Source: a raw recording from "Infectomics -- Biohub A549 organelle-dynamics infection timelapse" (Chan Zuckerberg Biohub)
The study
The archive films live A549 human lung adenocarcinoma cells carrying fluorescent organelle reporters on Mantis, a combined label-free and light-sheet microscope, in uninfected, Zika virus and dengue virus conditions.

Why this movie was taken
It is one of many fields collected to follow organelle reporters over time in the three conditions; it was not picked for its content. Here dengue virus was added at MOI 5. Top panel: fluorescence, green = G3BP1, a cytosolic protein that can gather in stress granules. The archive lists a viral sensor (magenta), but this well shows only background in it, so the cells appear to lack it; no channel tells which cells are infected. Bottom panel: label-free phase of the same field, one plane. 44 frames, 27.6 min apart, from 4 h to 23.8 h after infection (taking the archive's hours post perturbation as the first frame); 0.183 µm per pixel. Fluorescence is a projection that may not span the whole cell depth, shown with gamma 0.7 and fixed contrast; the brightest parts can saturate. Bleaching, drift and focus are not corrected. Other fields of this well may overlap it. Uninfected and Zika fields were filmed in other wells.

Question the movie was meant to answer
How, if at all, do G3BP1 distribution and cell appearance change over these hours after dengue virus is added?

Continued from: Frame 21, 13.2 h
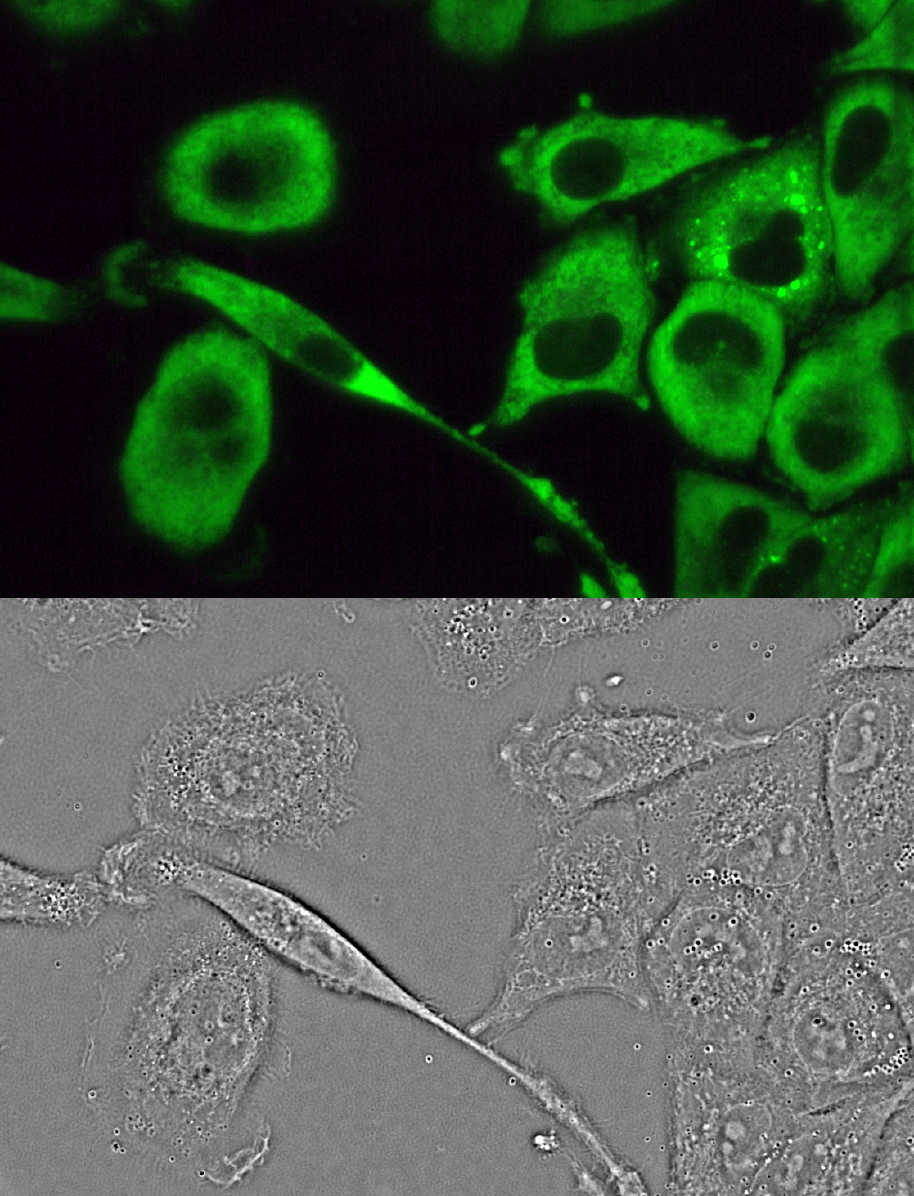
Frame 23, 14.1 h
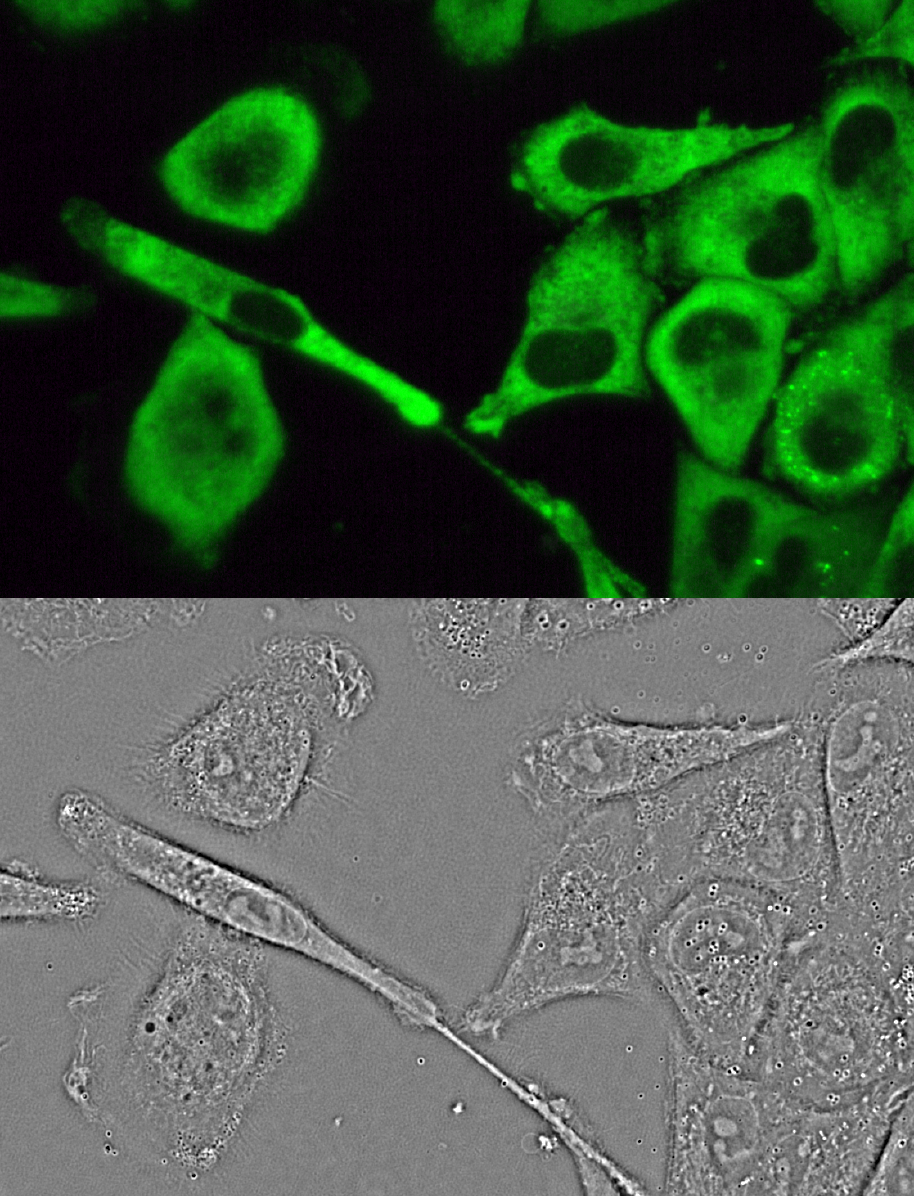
The first responding cluster cell has dissolved its G3BP1 condensates. At 13.7 h they are still large beside its nucleus, but by 14.1 h they are gone and the cytosol is brighter and even, so G3BP1 has probably dispersed rather than been degraded. Visible foci therefore lasted about two hours. Recovery of translation would explain this: GADD34-PP1 dephosphorylates eIF2α, and mRNAs return to polysomes. In other work, hepatitis C virus-infected cells cycle granules this way. Viral antagonism of granules is another possibility.

A cell lower in the cluster, diffuse at 13.7 h, now has many small foci around its nucleus, while the dim daughter still carries its own. Assembly and disassembly are thus out of step between neighbours, which argues against a shared shock but does not identify infection.

The migrating cell has slowed at its front after advancing by 13.7 h. Its rear cytoplasm is now a G3BP1-bright bulb on a thinning tether, probably thick cytoplasm drawn forward by contraction.

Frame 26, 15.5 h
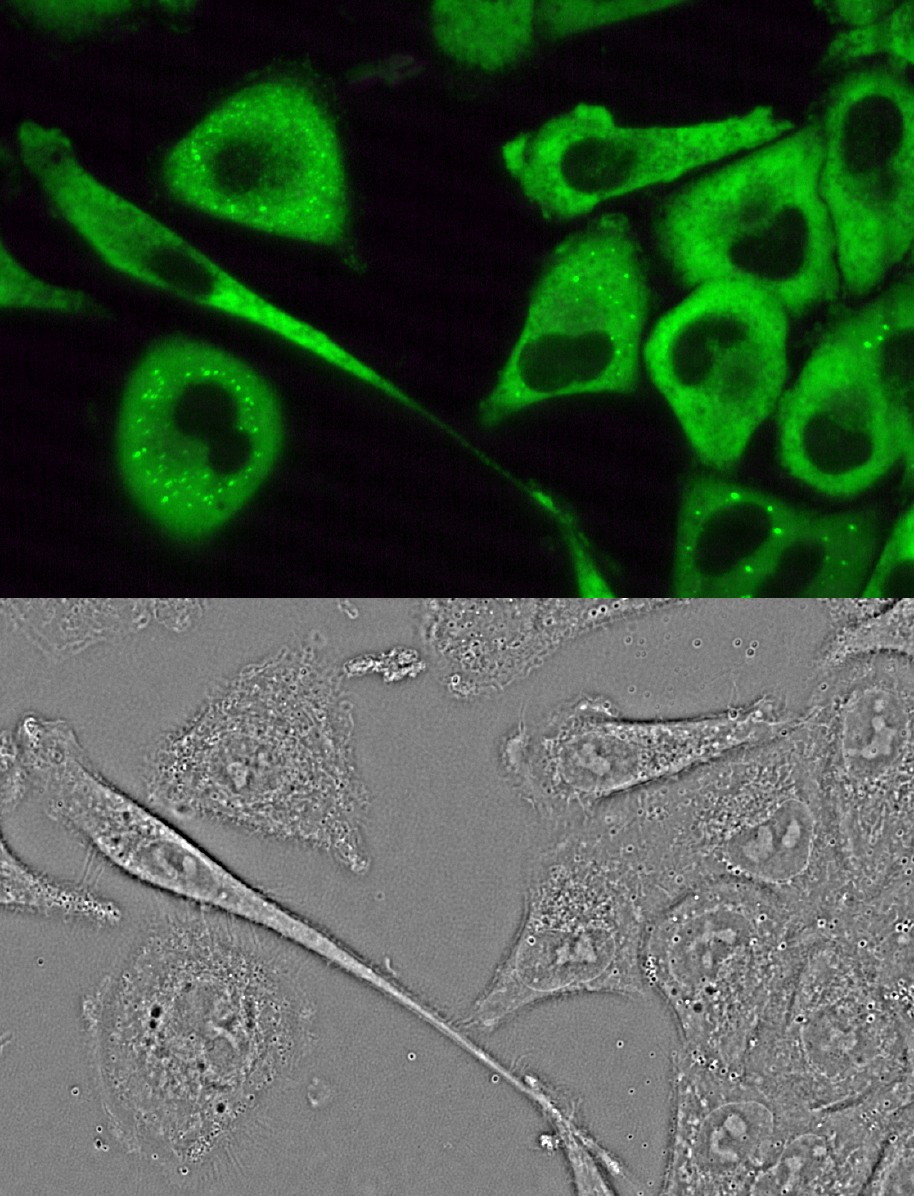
Stress-granule-like G3BP1 condensates now come and go across much of the field. The lower isolated cell, diffuse at 14.1 h, is filled with fine puncta by 14.6 h; these become fewer and larger and by 15.5 h form a ring around its two-lobed nuclear area. Fusion and transport along microtubules would probably produce this, although the sharper nuclear void may reflect cell shape or focus. The upper isolated cell follows only at 15.5 h. Because these cells lie apart from the cluster, cell contact is not needed for onset.

The triangular cluster cell condenses G3BP1 strongly at 14.6 h, then keeps only smaller, weaker foci. The lower cluster cell has cleared its foci by 15.5 h. Of the dim sisters, the lower retains foci, while the upper forms its first fine puncta at 15.1 h and larger bodies around its nucleus by 15.5 h, about two hours after its sister. Even sisters are therefore out of step. This strengthens the case for transient, asynchronous translational arrest and recovery. Viral RNA sensing could drive it, but infection is unmarked.

The migrating cell remains granule-free. Its rear bulb spreads back into a tapered tail as its nucleus advances about one nuclear length.

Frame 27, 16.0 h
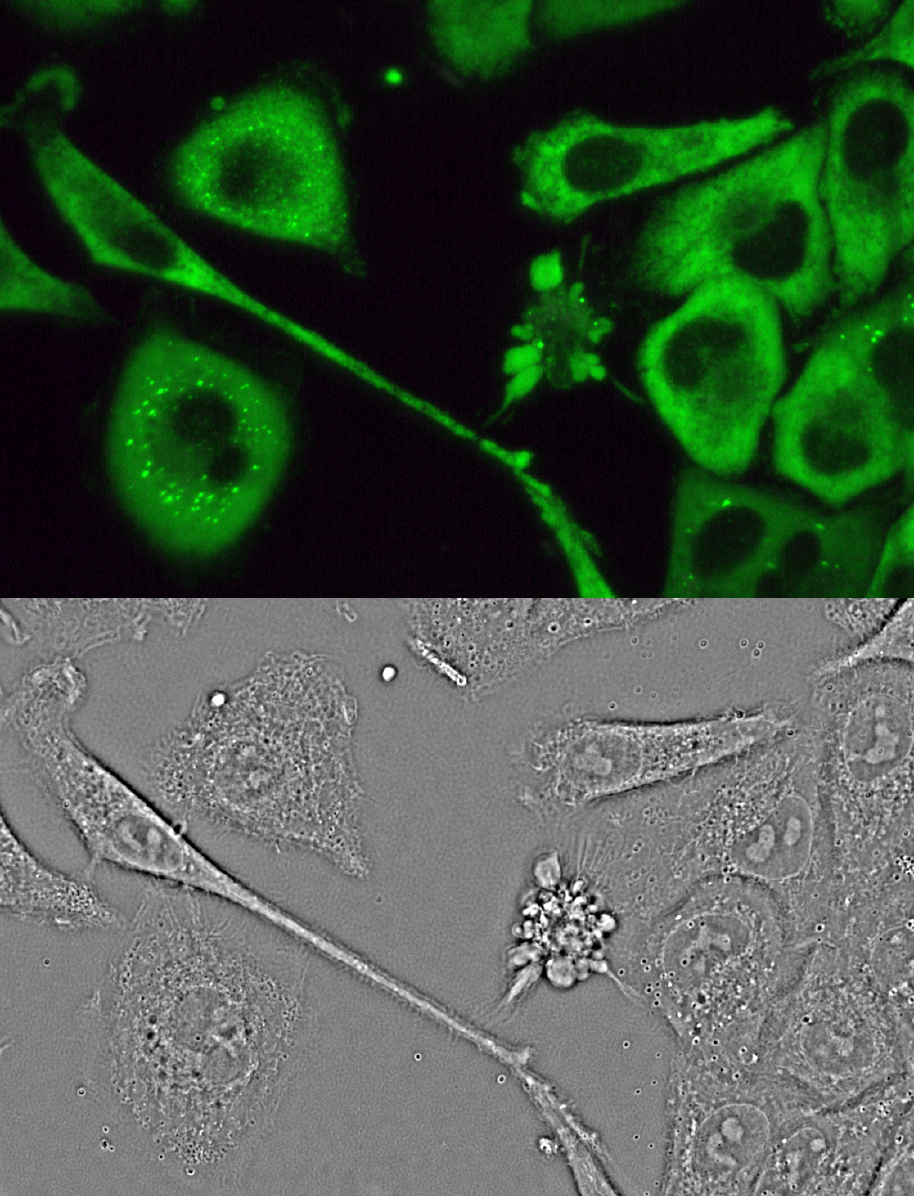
The triangular cluster cell that earlier condensed and then weakened its G3BP1 foci is now dying, most likely by apoptosis. It was flat with an intact nucleus at 15.5 h; by 16.0 h it has collapsed into a cluster of phase-bright blebs anchored by retraction fibres, and its nuclear outline is lost. In apoptosis, caspase-activated ROCK1 drives actomyosin contraction, which would fit collapse within one interval. G3BP1 remains bright in the blebs, so at least some probably still have sealed membranes, while the core is dim and keeps only a few foci. Unlike the earlier cytokinesis, there are no paired lobes. Prolonged stress or dengue infection could contribute, but one death proves neither, and other granule-bearing cells survive.

The lower isolated cell retains coarse condensates around its nuclear area, the upper one still holds scattered puncta, and the dim daughters keep theirs. The migrating cell remains granule-free; its long tail is now more evenly filled with G3BP1, probably through cytoplasmic redistribution.

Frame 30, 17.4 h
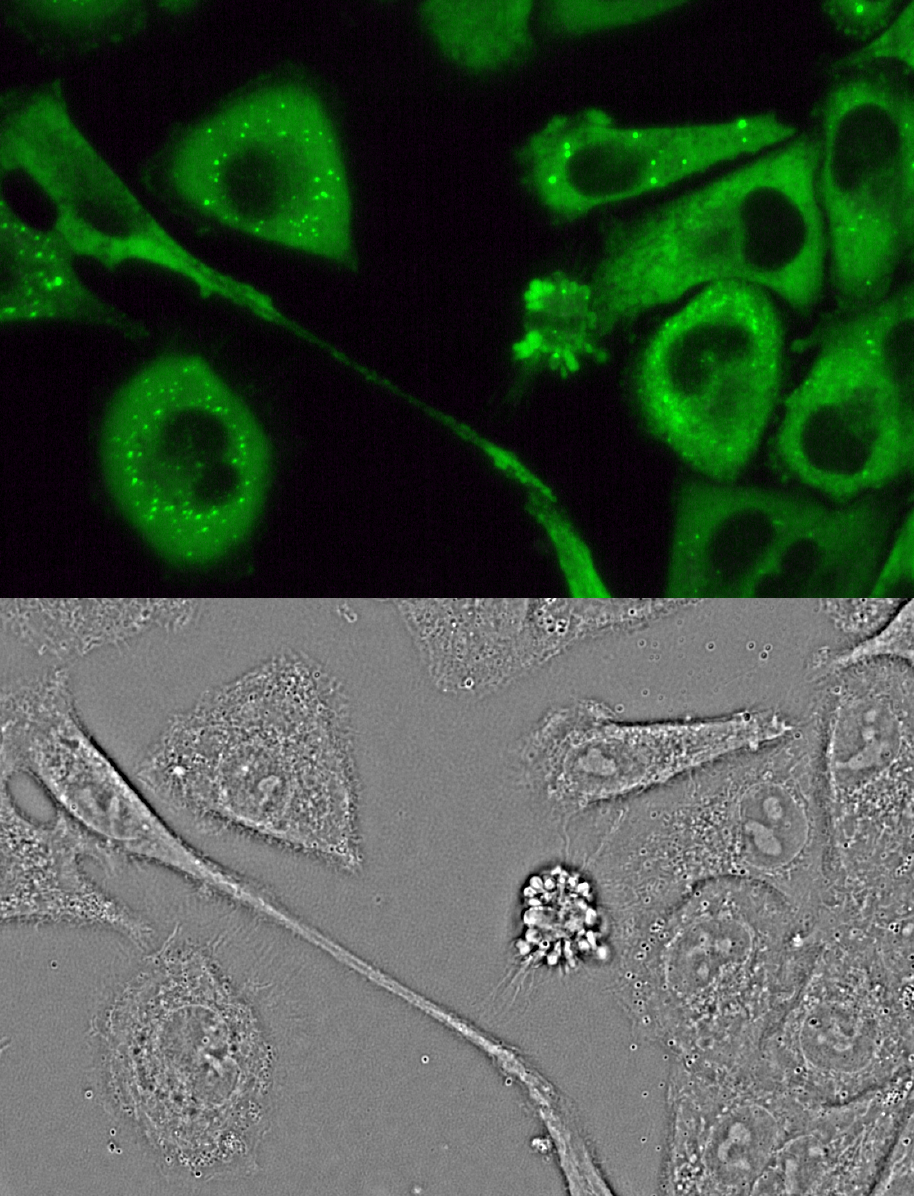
G3BP1 condensation spreads to more cells, and the new responders repeat the coarsening seen earlier. The tapered daughter of the first pair, only mottled at 16.0 h, fills with fine puncta by 16.4 h; by 17.4 h it has fewer, larger ones. The upper isolated cell coarsens similarly, and the cell at the field edge beside the migrating cell forms foci by 16.4 h. The elongated cell at the cluster's outer side also forms small puncta at 16.4 h, distinct by 16.9 h and already sparser at 17.4 h. Many small seeds giving way to few large bodies fits fusion of liquid-like stress granules. The rounded cluster cell with the indented nucleus becomes finely granular at 17.4 h, possibly starting assembly. Meanwhile the dim daughters have nearly cleared their foci, the lower after about four hours and the upper after just over two, probably as translation recovers.

The dying cell compacts and its largest blebs shrink, yet they still retain G3BP1, which favours apoptosis over early lysis.

The migrating cell stays granule-free while touching its granule-bearing neighbour. Its tether thins as cytoplasm gathers at the rear of its body, consistent with contraction. Infection remains unmarked.

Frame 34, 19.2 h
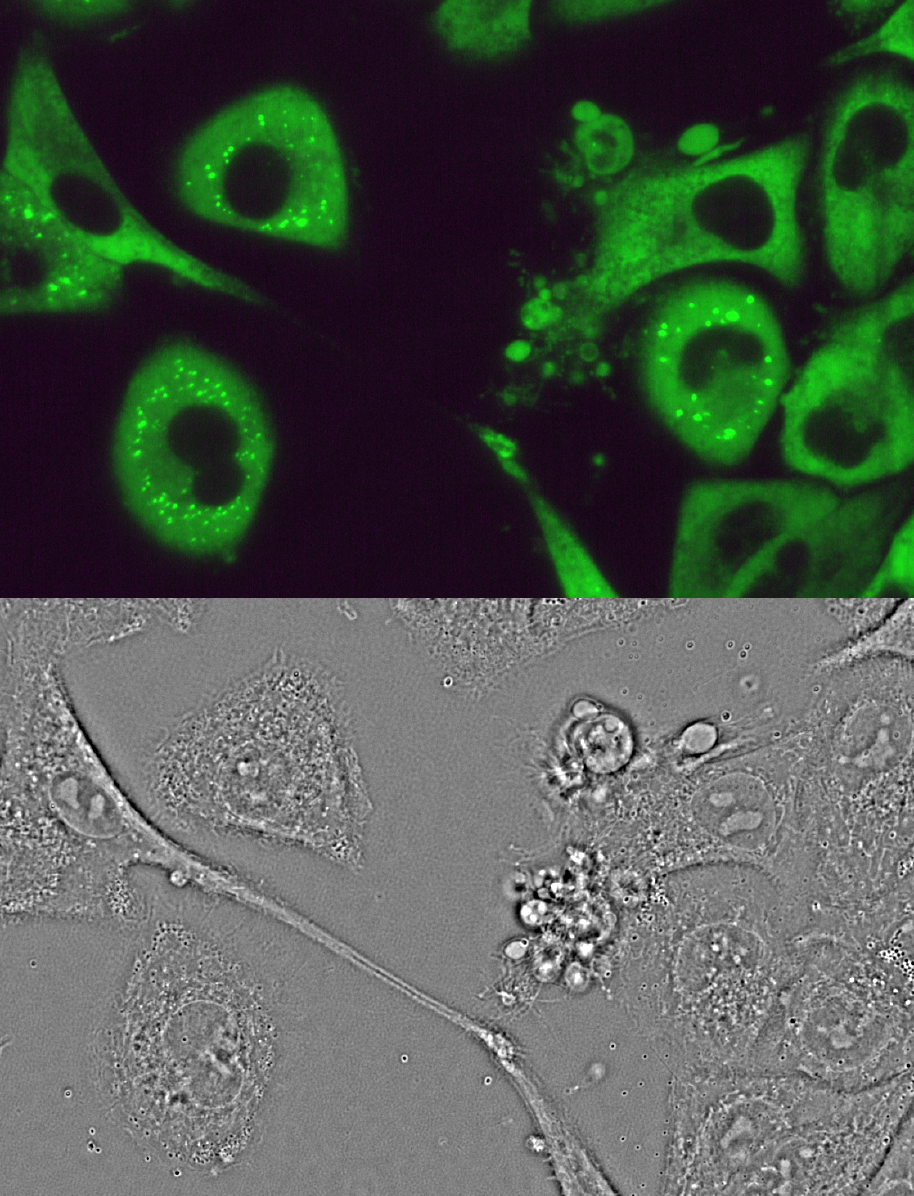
A second granule-bearing cell dies: the tapered daughter of the first pair. Still flat with a few coarse G3BP1 foci at 17.4 h, it has collapsed into blebs by 17.8 h while keeping a couple of foci. By 19.2 h it is a rounded remnant with detached G3BP1-filled bodies, as in apoptotic fragmentation. The first dying cell breaks up between 18.3 and 18.7 h; many of its vesicles are now G3BP1-poor while a few stay bright, so some membranes have probably become leaky (secondary lysis). Both cells died about 1.4 h after foci appeared, but the isolated cells keep theirs for longer and survive, so condensation alone does not commit a cell to death.

The rounded cluster cell confirms its onset. Fine grains cluster by 17.8 h and become fewer, rounder condensates by 19.2 h in smoother cytosol, consistent with fusion and recruitment.

The migrating cell's tether loses visible G3BP1 mid-length but persists in phase, so it has probably thinned rather than snapped. Infection remains unmarked.

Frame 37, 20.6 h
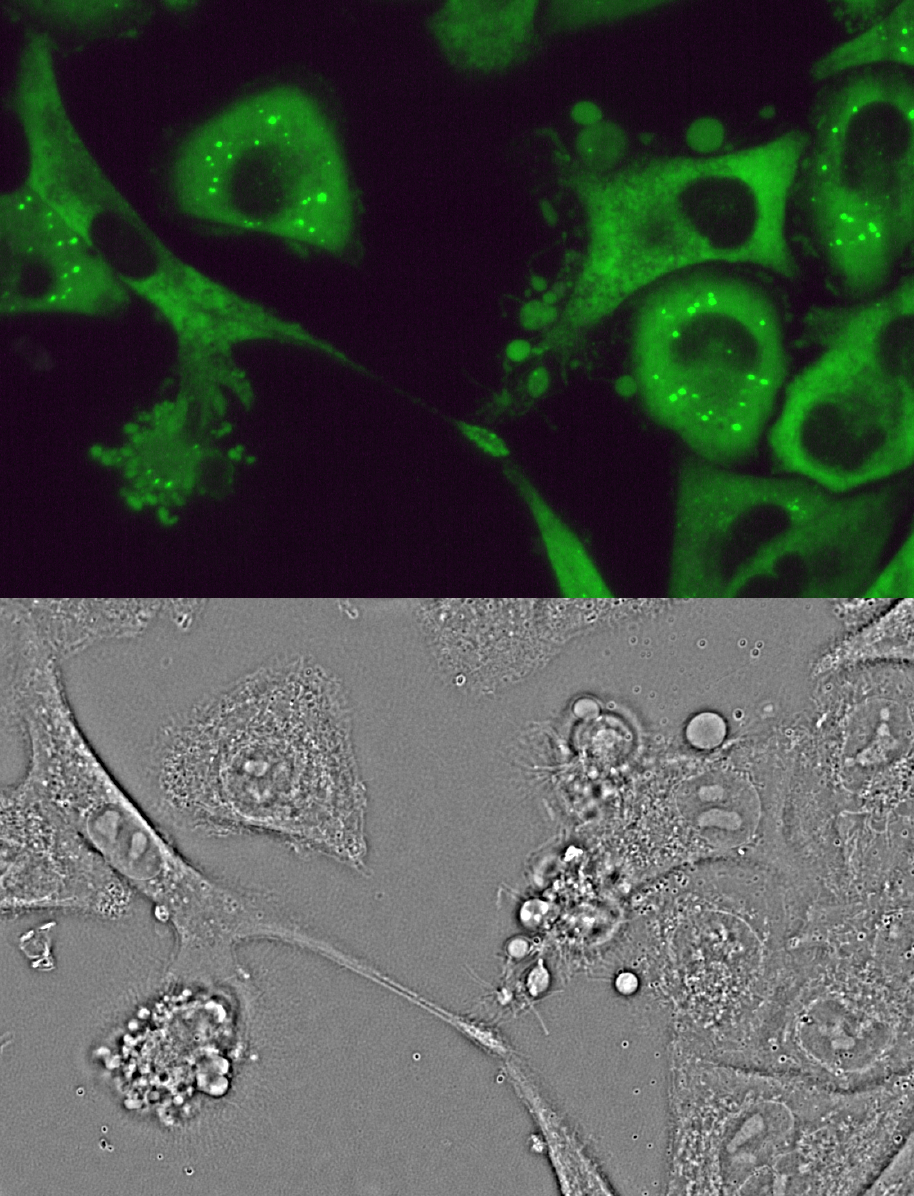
A third granule-bearing cell is now dying: the isolated cell with the two-lobed nucleus. It was flat with a clear nuclear void and coarse G3BP1 condensates at 20.1 h, but by 20.6 h it has contracted into a mass of blebs, consistent with apoptotic ROCK-driven contraction. This updates my earlier contrast: it survived about 5.5 h after foci appeared, so condensation does not set a fixed time to death. Only a few foci remain, and its dimness may partly reflect rounding beyond the imaged depth.

The migrating cell, already bulging toward it at 20.1 h, extends a frayed process against the dying cell. G3BP1 reappears along its tether, supporting continuity.

The elongated cell at the cluster's outer side condenses G3BP1 a second time. Its earlier puncta had cleared by 17.8 h and it was diffuse at 19.7 h; new foci appear by 20.1 h and are fewer and larger by 20.6 h. The upper dim daughter, clear since 17.8 h, also shows a few foci again. Both fit a second cycle of translational arrest. Older apoptotic bodies round up and lose internal structure, probably as they swell. Infection remains unmarked.

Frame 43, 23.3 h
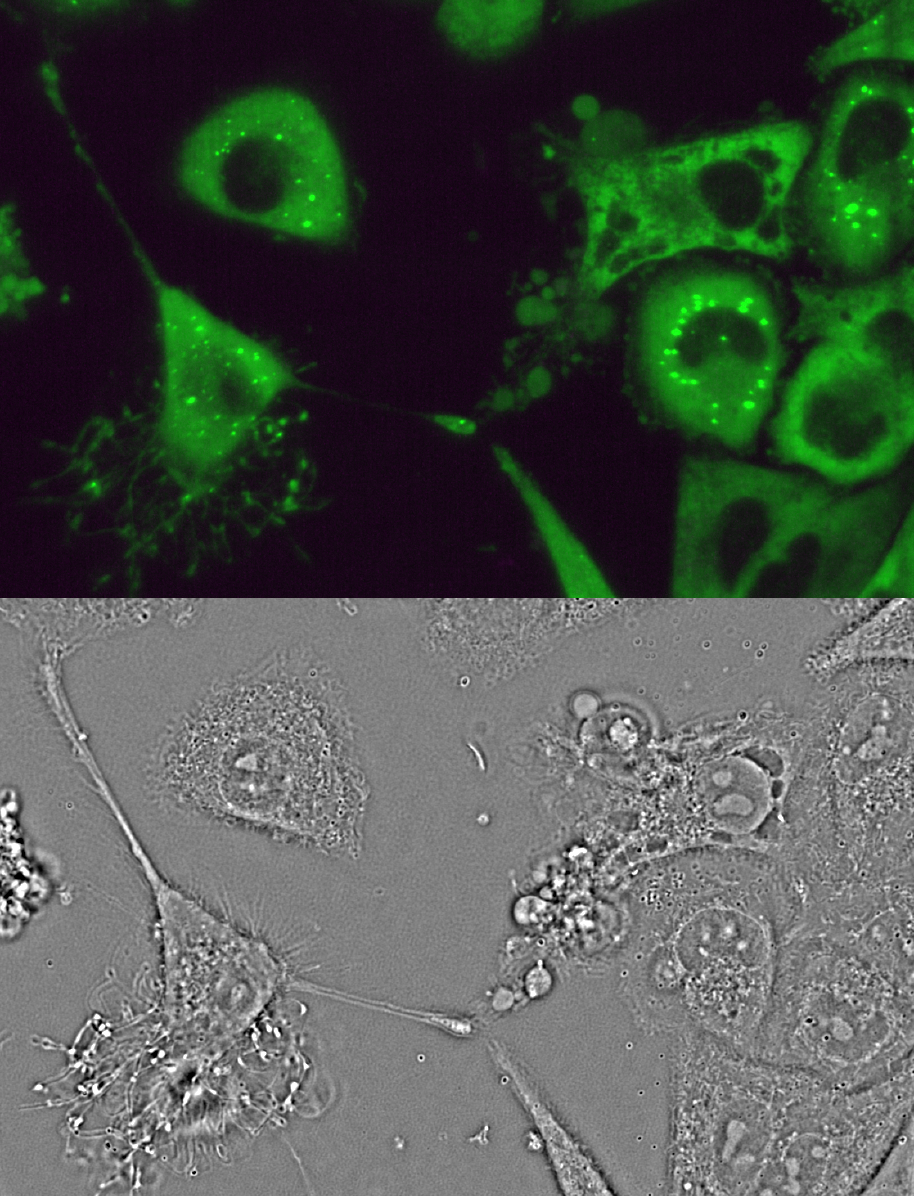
A fourth granule-bearing cell dies, while the third enters a different stage of dismantling. The edge cell beside the migrating cell, still flat at 22.0 h, is a mass of blebs by 22.4 h, about 6 h after its foci appeared. The isolated dying cell rounds up at 21.0 h, then becomes spiky and extends long, beaded processes by 22.0 h. They resemble apoptopodia, which in other cells help separate apoptotic bodies.

The migrating cell, long granule-free, draws its body toward this remnant, leaving a thin tail. By 23.3 h it is compact and carries its first scattered foci. Contact, mechanical strain or viral sensing could contribute. Its other tether parts from the tapered process beyond the bulb by 22.0 h, so the connection has now probably failed.

The cluster cell that was first to form and dissolve foci (11.8 to 14.1 h), granule-free since and now beside the older remains, develops G3BP1-poor spaces from 22.4 h. They could be vacuoles or locally thinned cytoplasm, and suggest another kind of distress some eight hours after its granules dissolved. The upper isolated cell survives with foci after nearly 8 h, and the upper dim daughter clears hers again. Infection remains unmarked.

